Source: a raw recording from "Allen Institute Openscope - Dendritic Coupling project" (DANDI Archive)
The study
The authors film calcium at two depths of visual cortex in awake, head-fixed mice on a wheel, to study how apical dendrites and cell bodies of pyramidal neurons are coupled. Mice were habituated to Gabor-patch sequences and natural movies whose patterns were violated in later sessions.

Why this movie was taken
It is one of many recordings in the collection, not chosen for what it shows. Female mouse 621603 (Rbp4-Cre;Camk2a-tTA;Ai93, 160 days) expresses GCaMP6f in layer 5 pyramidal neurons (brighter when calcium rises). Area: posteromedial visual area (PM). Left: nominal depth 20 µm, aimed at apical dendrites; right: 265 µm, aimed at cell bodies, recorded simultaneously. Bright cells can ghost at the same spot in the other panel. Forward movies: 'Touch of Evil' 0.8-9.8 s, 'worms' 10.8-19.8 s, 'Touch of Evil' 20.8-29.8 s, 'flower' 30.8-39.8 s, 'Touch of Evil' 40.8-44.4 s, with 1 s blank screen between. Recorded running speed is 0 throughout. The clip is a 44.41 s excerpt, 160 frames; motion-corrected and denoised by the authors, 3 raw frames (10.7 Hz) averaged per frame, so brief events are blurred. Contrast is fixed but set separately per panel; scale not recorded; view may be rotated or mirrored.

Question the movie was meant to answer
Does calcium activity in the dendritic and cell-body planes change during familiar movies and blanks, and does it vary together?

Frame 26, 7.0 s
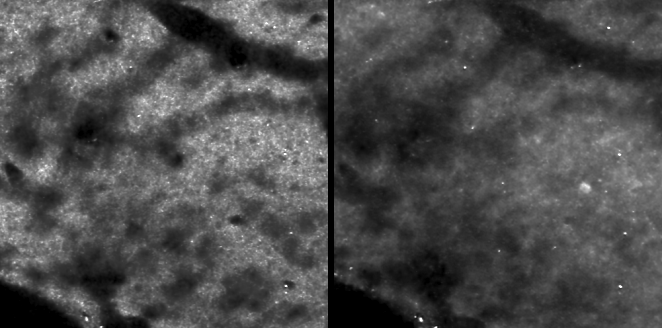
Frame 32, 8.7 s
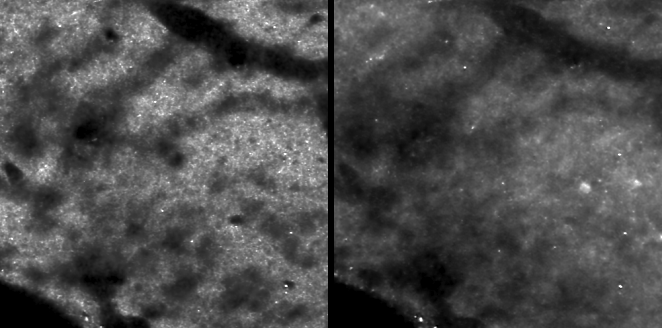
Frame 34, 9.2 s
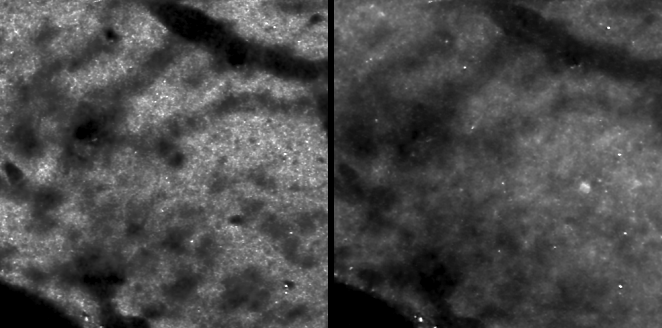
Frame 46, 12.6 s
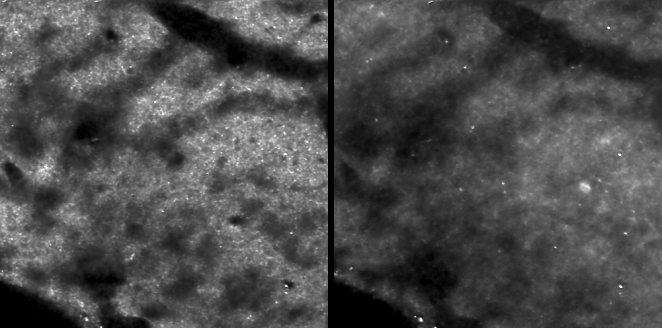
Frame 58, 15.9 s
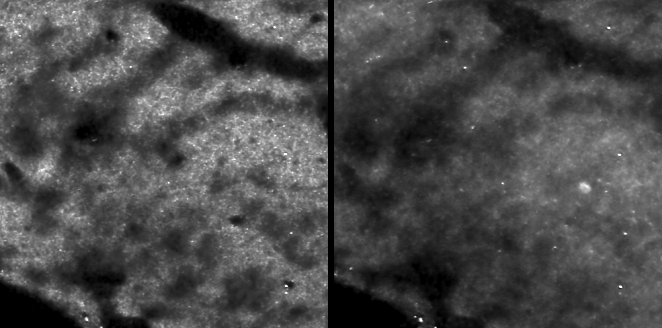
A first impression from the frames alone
Partly recruited sequence with preserved order early in 'Touch of Evil'. Seen: roughly 1-3 s into each showing, a group of distant structures fires. The second showing ran small site with beaded tufts (21.8-22.1 s), edge structure (22.3 s), compact site (23.2 s). The third ran small site with beaded tufts (41.9-42.5 s), edge structure (43.0-43.3 s), only a slight compact-site gain. The first ran edge structure (3.1 s), then compact site (3.4 s), without the small site. The members differ, but those that fire keep their order. The notes judged sites one by one; order across sites is a separate observation. The lag from small site to edge structure changes from about 0.5 to 1.1 s, so it is not rigidly clocked. Inference: successive scene features driving different cells would explain it most simply; an internally linked ensemble would be more unusual.

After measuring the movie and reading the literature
Film-timed cells fire, without a fixed order
In three showings of a film clip, several spots of cortical activity brightened one to three seconds after the start, but a spot the first reader missed swapped order with another in one of three showings, so a fixed sequence is not supported and each cell following the film on its own timing is enough to explain what is seen.

What cannot be tested here comes first: three showings, the last cut short, cannot separate a linked sequence from independent timing, and no scrambled clip or usable spontaneous control was available.

The transients are real. A small deep site brightens with beaded tuft processes in 2 of 3 showings of 'Touch of Evil'; a cell cut by the image edge brightens in 3 of 3; a compact site brightens strongly in 2 of 3. The beads are not at the small site's mirrored position, so they are not its simple ghost.

The rule that members may drop out but never swap fails once all recurring sites are counted. A spot the reader did not list fires in 3 of 3 showings, leading the edge cell by 0.81 s once and following it by 0.43 and 0.53 s twice. Among the reader's three sites order holds at half-rise in 2 of 2 showings for each adjacent pair, but one lag is 0.15 s, below the 0.28 s frame, and at 10% rise each pair reverses once. Denoising and frame averaging could produce those smallest lags; they do not explain the larger swap.

Order that remains does not require linkage. Mixing latencies across showings puts small before edge in 6 of 6 combinations, and edge before compact in 4 of 6 at half-rise. From showing 1 to 2, sites shift in different directions; from 2 to 3, the three measurable sites all shift later, which a shared drive could also give. Compact fires in 'worms' without the others, and locking of small and compact is not significant.

One of four other movies, PM in mouse 660986, repeats film-specific order: 34 sites, tau 0.44, p<0.001, absent in five pairings of different films. Among its 20 time-locked sites, 58 of 66 close pairs kept order, as independent jitter predicts. A positive control shows this test detects a fully shared shift less than half the time, so it counts only weakly against linkage. That mouse was running, so shared arousal is open. V1 and flower repeats shared too few sites; V1 also showed shared order between different films.

I favour independent responses to successive film content with unreliable participation, about 70%; that film content is the cause is inferred. Coincidence and site selection take about 23%. The nearest paper opened, PMC8397750, reports time-precise, gain-variable movie episodes in V1; PMC10619982 reports movie-fields in AM-PM. The record does not report sequences and I found no paper on this dandiset. Nothing beyond a small layer 5 PM instance remains as new.

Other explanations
1. Coincidence plus post hoc site choice (about 23%). For: each pair agrees in only 2 of 2 showings (chance 1/2 each, 1/4 for both), an unlisted site reverses in 1 of 3, order is threshold-dependent, small and compact locking is not significant by circular shift. Against: edge and missed site fire near film start in 3 of 3. It can coexist with locking of those two.

2. Internally linked ensemble with flexible clocking (about 6%). For: small, edge and compact keep order at half-rise in 2 of 2 showings per pair; from showing 2 to 3 edge (+0.85 s), missed site (+0.95 s) and small (+0.20 s) all shift later. Against: from showing 1 to 2 shifts differ in sign (edge -0.85, compact -0.15, missed site +0.39 s); a site present in 3 of 3 showings swaps order; compact fires at 18.8 s without small or edge. The replicate test finds nothing but has low power. Spontaneous order untested.

3. Motion, crosstalk, denoising or averaging (about 1% for the events themselves). Temporal denoising, 3-frame averaging and gamma can blur onsets and create the early ramps, so lags under about 0.3 s, including edge->compact in showing 1, could be produced by processing. They do not readily produce local spots at separate positions, nor the 0.8 s lead and 0.4-0.5 s trail of the missed site. Arousal and pupil data were not available; running was 0 throughout.

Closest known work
Nearest opened: PMC8397750 (passages). Mouse V1 layer 2/3 natural-movie responses are sparse episodes precise in time but unstable in gain across weeks. Same: repeatable moments, variable strength. Differs: V1, L2/3, 30 trials per session; no single-showing rank order across cells in the passages read.

PMC10619982 (opened, passages): 97% of thalamo-cortical neurons including AM-PM have movie-fields, also in immobile mice; scrambling frames spares visual-cortical selectivity far more than hippocampal. Same: PM cells tuned to film segments. Differs: many repeats, single-unit firing, no L5 tuft imaging.

PMC10860604 (opened): sister OpenScope study, different stimuli.

Search abstracts only: PMC7018721 (sparse variable V1 populations, static images); PMC8376248 (coactive L2/3 ensembles, not order); PMC6974354 (L5 tuft-soma coupling).

What is left as new: only a small L5/PM instance; no new principle.

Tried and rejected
Automatic onset detector alone: placed edge in showing 3 at 41.7 s, on a slow ramp before the fast rise at 43.0-43.3 s; latencies remeasured with seven criteria.
Whole-field rank correlation in the main movie: 4 sites shared by showings 1 and 2, tau 0.67, p 0.16, uninformative.
Order beyond independent locking, mouse 660986: no excess, but the added positive control showed low power, so the earlier reading of it as strong evidence was dropped.
Same-field Gabor movie: shift about 3-6 px (output cut off); clear transients only at or near compact and second-compact.
V1 repeats: 3 shared sites.
Tuft automatic detection: 0 sites shared between showings 1 and 2, so the beads rest on visible frames and one trace.

